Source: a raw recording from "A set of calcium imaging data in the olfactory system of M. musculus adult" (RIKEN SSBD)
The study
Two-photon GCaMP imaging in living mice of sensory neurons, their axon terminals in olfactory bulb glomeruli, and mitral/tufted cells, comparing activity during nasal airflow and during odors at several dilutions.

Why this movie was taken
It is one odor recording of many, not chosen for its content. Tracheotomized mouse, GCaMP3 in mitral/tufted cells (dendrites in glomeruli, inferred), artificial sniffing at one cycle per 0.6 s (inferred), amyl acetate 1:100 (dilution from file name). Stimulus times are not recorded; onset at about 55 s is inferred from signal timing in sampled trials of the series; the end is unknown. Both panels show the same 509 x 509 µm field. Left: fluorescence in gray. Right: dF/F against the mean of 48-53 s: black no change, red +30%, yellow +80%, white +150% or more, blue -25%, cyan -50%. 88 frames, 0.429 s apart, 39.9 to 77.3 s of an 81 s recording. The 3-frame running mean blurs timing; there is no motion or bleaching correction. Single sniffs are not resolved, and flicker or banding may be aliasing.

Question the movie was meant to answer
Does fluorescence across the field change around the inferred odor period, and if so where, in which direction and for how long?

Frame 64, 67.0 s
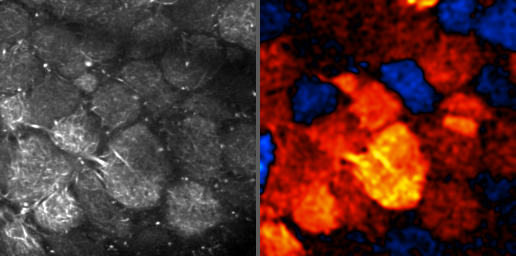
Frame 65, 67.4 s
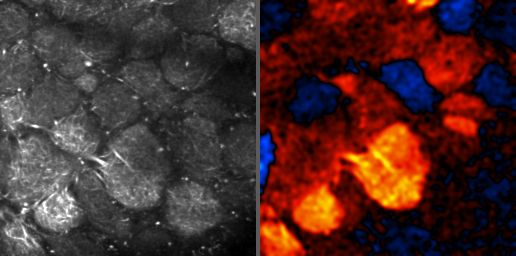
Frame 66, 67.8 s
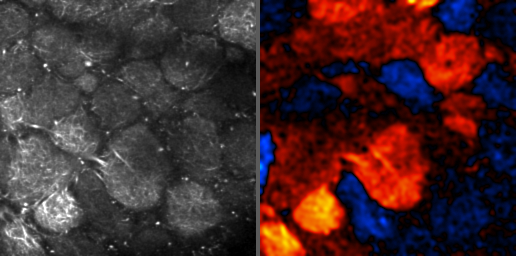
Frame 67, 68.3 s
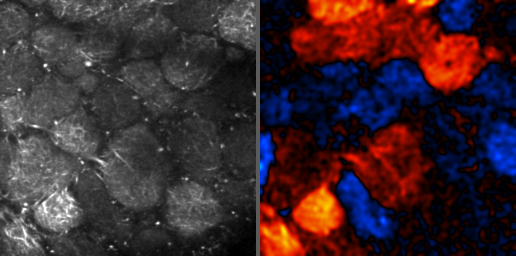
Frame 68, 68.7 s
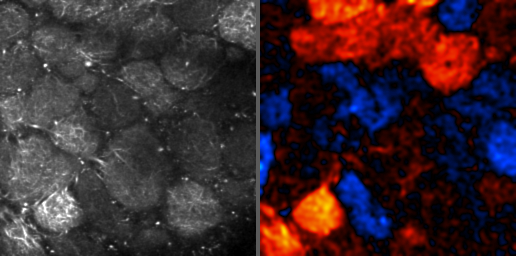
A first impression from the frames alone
A contiguous group of glomeruli switches on as others switch off, and the excitation reaches the elongated glomerulus last. Seen: tissue toward the upper edge stays within about 5% of reference for roughly 12 s of probable odor. It then rises to about 11% at 67.4 s, 20% at 67.8 s and 29% at 68.7 s, while the oval glomerulus collapses. The round far-side glomerulus is already raised by 67.0 s and peaks near 27% at 67.8 s. The elongated one becomes positive only about 70-71 s, starting at the tip nearest the round one. Known: off responses exist in mitral and tufted cells. Unexplained: the off responders touch each other instead of being scattered, and they seem to be recruited in sequence. Inference: a shared inhibitory or short-axon-cell domain lifted locally, a receptor family that recovers from over-drive as concentration falls, or spread between neighbours. Scan order cannot explain lags of seconds.

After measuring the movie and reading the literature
Smell-off glomeruli fire in two separate waves
When a strong banana-like smell ends, several spots in one mouse's smell centre light up instead of going dark: six at once and three about a second later, in the same order on all three trials, and two of the late spots lie far from the early ones, so spread between neighbours is unlikely.

The decisive tests of cause, air-only trials, other dilutions, sensory axons and inhibition block, could not be run here. What follows is a firm observation with an untested mechanism, from one field in one mouse.

When the amyl acetate response collapses near 67.5 s, other glomeruli become active. The field moves at most 0.3 px, no frames repeat, and three trials give offset maps correlated 0.98-0.99. The same subtraction before odor finds almost nothing (0.1% of pixels against 21%).

The sequence is real but needs redescribing. Of 11 off-rising units, six upper ones reach half their rise at 67.2-68.1 s, with the decay of odor-driven glomeruli. Three, including the elongated one, follow at 68.8-69.5 s; two are intermediate. Every late unit follows every early one in 3 of 3 trials. The elongated glomerulus fires at odor onset, is suppressed to about -15%, then climbs through zero, so timing its zero crossing overstates its delay. The round one ramps throughout the odor.

Spread between neighbours is unlikely. Across the shared border, half-rise time steps from 67.45 to 68.8 s, and the elongated glomerulus rises first at its lower tip, not where it faces the round one. Two of three late units lie about 480 um from the top-edge one with the same delay. Against this, latency shows a top-to-bottom trend that reaches p 0.04 from 2 of 11 sources, and all early units lie in the upper half, so position and type are partly confounded. Contiguity is visible, but clustering is marginal and vanishes when possible subdivisions are merged.

Lower level during odor goes with later off rise (rho -0.75, n = 11; -0.80 when merged, n = 9). Subtracting the surround leaves the late units late, though it delays one early unit, upper-middle, to 68.7 s. The three-frame average blurs starts but cannot create a 1.2 s lag. The rule is incomplete: only 3 of 5 transient-then-suppressed glomeruli rebound. I infer release from inhibition for the early wave and, less surely, high-affinity glomeruli re-entering their range for the late one. The late units are fast at onset (p 0.02), but so are the two that never rebound. Rebound in sensory neurons fits equally well.

Offset responses of mitral/tufted glomeruli, including rebound after suppression, are already described in mouse (PMC13066794). What remains is a repeatable two-step order in one field, not found in the passages read. The probable source paper could not be opened, so whether its Figure S4 shows these traces is unknown.

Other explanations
1. Spread of excitation between neighbours. For: the elongated unit touches the early group and lags; among 11 choices of source unit, latency rises with distance from one upper unit (rho 0.65, p 0.04), with several others at 0.5-0.6 (p 0.06-0.15), and falls with distance from bottom centre (rho -0.66, p 0.04). So a top-to-bottom trend exists. Against: rho 0.27, p 0.45 from the round one; a border step; almost flat timing inside the elongated unit; equal delay in isolated distant units. About 7%.
2. A local disinhibited domain. For: the upper group is contiguous and mostly near-silent during odor. Against: kinetics differ within it (top-edge keeps 16-29% of peak near 75 s, upper-middle 64-75%); clustering not robust. Possible for the early wave, about 20%.
3. Sensory-neuron origin (receptor inhibition or over-drive with rebound, relayed). Fits everything seen; untested without axon imaging. About 35-40%, overlapping the best explanation.
4. Artefact. Motion, splice and surround bleed tested and too small. The 3-frame mean blurs about 0.4 s each side, so the start of each rise is uncertain, but it acts equally on all units and cannot create a 1.2 s lag. Raster time within a frame is under 0.43 s. Display floor may inflate amplitudes. Out-of-focus glow may make the upper region look more continuous (gaps rise too, +18% above plateau in the main movie). Under 3% for the whole effect.
5. A valve or second-odor pulse at offset: not excluded without an air-only trial. About 10%.

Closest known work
NEAREST: PMC13066794 (opened): two-photon GCaMP6f of mouse mitral/tufted glomeruli. Distinct glomeruli active after odor offset, OFF patterns anticorrelated with ON, rebound excitation after suppression mentioned. Same: the core phenomenon, in the same compartment. Differs: other odors, 5 s stimulus; passages read gave no off latency per glomerulus or contiguity. Left as new: two off-latency classes in one field, related to level during odor.
PMC11908152 (opened): mitral/tufted glomeruli with increasing-then-decreasing concentration responses, linked to higher-affinity input and inhibition. Makes the late-class reading plausible; no offset sequence in passages read.
PMC4219419 (opened): mitral cells occasionally show off responses; none in almost 1000 tufted odor pairs.
PMC3578271 (opened): OFF juxtaglomerular cells, and 2% of 91 glomerular regions OFF; isoamyl acetate used for one OFF example.
PMC8059884 (opened): suppressive and biphasic glutamate input; suppression mostly present in the input.
PMC6397952 (opened): mitral/tufted cells tuned to concentration decrease.
PMC7335155 (opened): antagonism in sensory neurons.
PMC4585128 (opened): no match for offset terms.

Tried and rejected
Spread from the round glomerulus (border step; rho 0.27). A distance-latency law: depends on the source chosen (2 of 11 reach p 0.04, uncorrected). Robust clustering (lost with stricter threshold or merged ROIs). Motion, repeated frames, noise. Surround bleed as the cause of the lag (late units shift by at most 0.2 s; the intermediate left unit shifts from 68.3 to 67.9 s and upper-middle from 68.0 to 68.7). A universal rule that transient-then-suppressed glomeruli rebound (3 of 5; rho -0.32, p 0.13). Ten searches did not return the source paper or an off-latency map.

